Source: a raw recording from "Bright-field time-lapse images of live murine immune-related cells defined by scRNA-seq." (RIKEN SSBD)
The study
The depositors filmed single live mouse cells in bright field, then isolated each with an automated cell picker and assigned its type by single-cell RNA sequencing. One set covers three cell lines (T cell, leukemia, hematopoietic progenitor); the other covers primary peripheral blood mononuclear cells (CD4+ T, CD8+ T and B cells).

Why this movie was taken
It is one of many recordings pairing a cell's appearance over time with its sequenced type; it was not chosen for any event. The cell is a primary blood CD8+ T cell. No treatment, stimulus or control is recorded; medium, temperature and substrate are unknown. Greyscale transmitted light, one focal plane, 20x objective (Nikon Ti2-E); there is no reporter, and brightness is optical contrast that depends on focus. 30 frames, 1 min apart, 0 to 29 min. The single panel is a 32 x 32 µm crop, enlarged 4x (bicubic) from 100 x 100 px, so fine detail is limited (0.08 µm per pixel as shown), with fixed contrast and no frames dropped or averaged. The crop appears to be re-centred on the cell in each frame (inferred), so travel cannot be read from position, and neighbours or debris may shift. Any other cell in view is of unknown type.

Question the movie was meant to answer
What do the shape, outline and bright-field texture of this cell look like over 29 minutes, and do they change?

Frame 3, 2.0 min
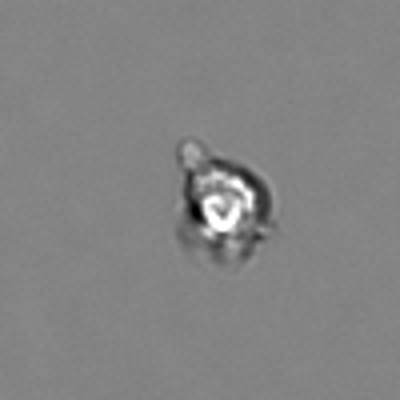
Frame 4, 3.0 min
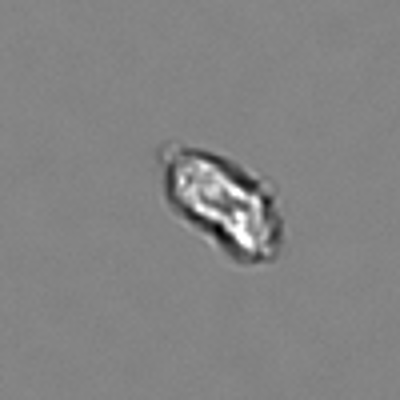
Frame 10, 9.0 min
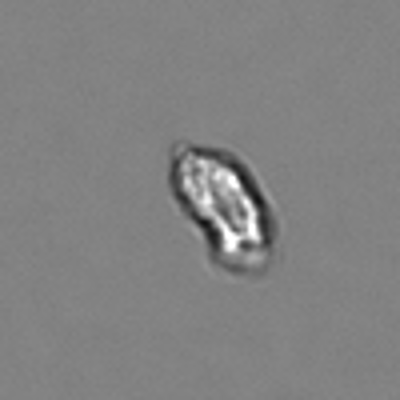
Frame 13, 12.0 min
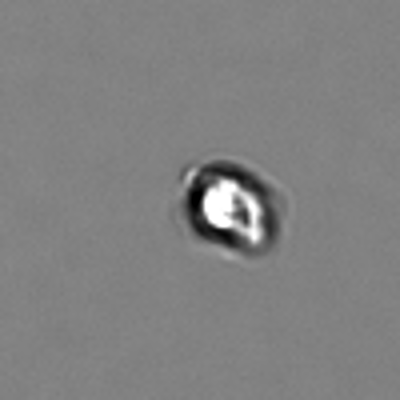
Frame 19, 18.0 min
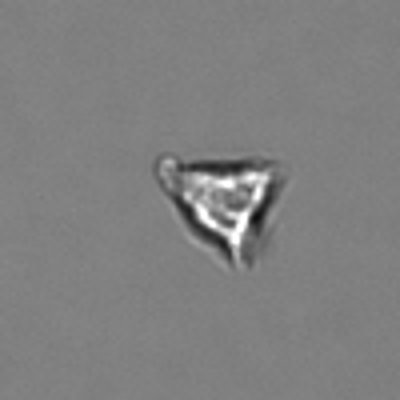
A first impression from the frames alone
The knob returns in nearly the same compass direction after every compaction. Frames: wherever the knob or bump is visible (for example 2-5, 8-10, 12-13, 15-19 and 22-26 min), it lies within roughly one quadrant of the field, while most lobes, fans and the final sheet open toward the opposite quadrant. Re-centring removes travel but not rotation, so this is a real orientation if the crop was not rotated. It holds even though the cell loses its outline at 1, 5-6, 12, 16 and 20 min and becomes triangular at 18 min. A cell that repolarised at random, or drifted and rolled freely, should scramble this direction. Inference: the rear may keep a lasting cortical memory through rounding, the knob may tether the cell to the substrate, or an outside bias (flow, gradient, stage tilt) may set the axis. The notes treat the knob as a uropod but do not draw on its constant direction.

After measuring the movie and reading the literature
Blood T cell keeps its knob behind it
One mouse blood T cell that repeatedly rounds up and stretches out mostly keeps a small knob at its trailing end for half an hour while it moves almost straight, and because all six cells examined headed a similar way, something outside the cell may set the direction.

Tests first. The claim needs unbiased knob bearings, true travel, a turning cell for contrast, and the cause of the heading. The first three were run. The last could not be: there are no uncropped fields, tracer particles, faster frames, labels or inhibitors. Against the claim, minute-by-minute knob bearing does not covary with heading in the main cell, and an automatic outline measure does not show lobes clearly opposite the knob (17 of 28 frames).

What is seen: with frames shuffled and rotated by hidden angles, 20 of 24 knob picks in this CD8+ cell still fall within 45 degrees of up-left, and seven episodes between compactions agree far better than random repolarisation would give (p 4e-5). My earlier unblinded picks were tighter (24 of 25), so picking inflated the effect but did not make it. Four blind picks disagree.

The record says travel is lost in the re-centred crop. It can be recovered, because faint background texture registers between frames well above pairings of unrelated movies. The cell moved 359 um toward the lower right, nearly straight, at about 14 um per minute. The knob lies behind it in 19 of 23 frames by incoming travel, and it is not pinned to the substrate, having moved 343 um. At minute sampling the cell keeps moving through 5 of 6 compaction frames.

The contrast is plate8_18, the only other cell scored. Its path bends, and its knob follows travel (20 of 25 within 45 degrees; correlation with incoming heading 0.59, p 0.0008). Constant bearing in the main cell is therefore best read as constant heading, in 2 of 2 cells scored.

What sets the heading is inference. Six of six cells head 48-76 degrees, and near-round T cells also move, which suggests flow, convection or tilt. These cells are not independent, since two share a background. Steady stage drift is bounded in three movies with near-stops but not in the main one.

Could processing have produced it? Re-centring hides travel but adds no rotation, and the background registers by translation alone. Upscaling and saturation limit which bump is called the knob. No averaging was applied. The reference texture may be optical, which bears on travel but not on knob bearing.

A stable rear that accompanies persistent T-cell migration is published (PMC2808253, opened); flow-set heading is also known (PMC6527389). What remains is an instance in primary blood CD8+ cells. Whether the same knob persists, and whether it causes anything, is untested.

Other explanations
1. Knob fixed to one substrate point: excluded, since the knob position moves 343 um. A sliding adhesive tail is not excluded.
2. Lasting cortical memory independent of travel: needs filming faster than 1/min plus ERM/CD44 labels and ROCK inhibition; none can be run. Not required, because at minute sampling the cell keeps moving through 5 of 6 compaction frames, but not excluded; about 25% as a contributor.
3. Passive drift with a trailing tail acting like a vane: fits 6 of 6 headings and moving round cells; about 35-40%. Needs tracer particles or uncropped fields, not available.
4. Autonomous persistent crawling without outside bias: fits the main cell; disfavoured by the shared headings; about 20-25%.
5. Stage or camera drift adding to travel: the texture may belong to optics or dish (plate8_18 and plate5_92 backgrounds match, r 0.79, small overlap). A steady drift is bounded in 3 of 6 movies that contain steps of 1.5 um/min or less (B cell 16 of 29, plate5_20 1, plate8_18 1), but not in the other 3, including the main movie (minimum 4.1 um/min). Main and plate5_20 speeds are uncorrelated (rho -0.17, p 0.39), though simultaneity is unknown. About 15% as a material contribution. Drift would not move the knob's bearing, only the travel comparison.
6. Picking bias: real but not decisive; blind R 0.71 against 0.94 unblinded.

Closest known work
Nearest opened: PMC2808253. CCRF-CEM T cells crawling on ICAM-1 with CXCL12 have a stable uropod 'which could dictate the axis of migration'; losing it by microtubule disruption gives frequent turning. Same: stable rear with persistent heading. Differs: stimulated leukemia line, no compaction cycles. What is left as new is only the case: primary blood CD8+ T cells, no recorded stimulus, repeated compactions.
PMC8595366 (opened): strong rear of HL60 neutrophil-like cells is refractory to new inputs through RhoA/ROCK/myosin II. Differs: cell type, channels, optogenetic challenge.
PMC6527389 (opened): CD4+ T cells go upstream on ICAM-1 and downstream on VCAM-1 under imposed flow. Differs: known shear; none is recorded here. It cites Valignat 2014 on wind-vane uropods, which I searched for, did not find and did not open.

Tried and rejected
Background correlation within +/-12 px mostly failed, because the cell moves further per minute; wide masked registration worked.
Measurements against the reading: blind knob-heading correlation not significant in the main cell; protrusion side 17 of 28 and skew 15 of 28 do not show a clear front-lobe, rear-knob outline in the main movie; in plate8_18 leading exceeds trailing in only 12 of 27 and skew is positive in 9 of 27. The long axis follows travel in the main movie and plate8_18 (both median 15 deg; chance 45), plate8_29 (12) and plate5_20 (23), but not in plate3_77 (50, n=7). The leading side protrudes more in plate5_20 (20 of 27), plate3_77 (24 of 28) and plate8_29 (22 of 28), but not in the B cell (4 of 12).
Speed against elongation: none in the main movie, rho 0.16, p 0.40. Lag scan of main and plate5_20 speeds: no clear lag. Other background pairs did not match or overlap, leaving the reference frame undecided.
Cannot be run: uncropped fields, tracers, faster filming, labels, inhibitors.

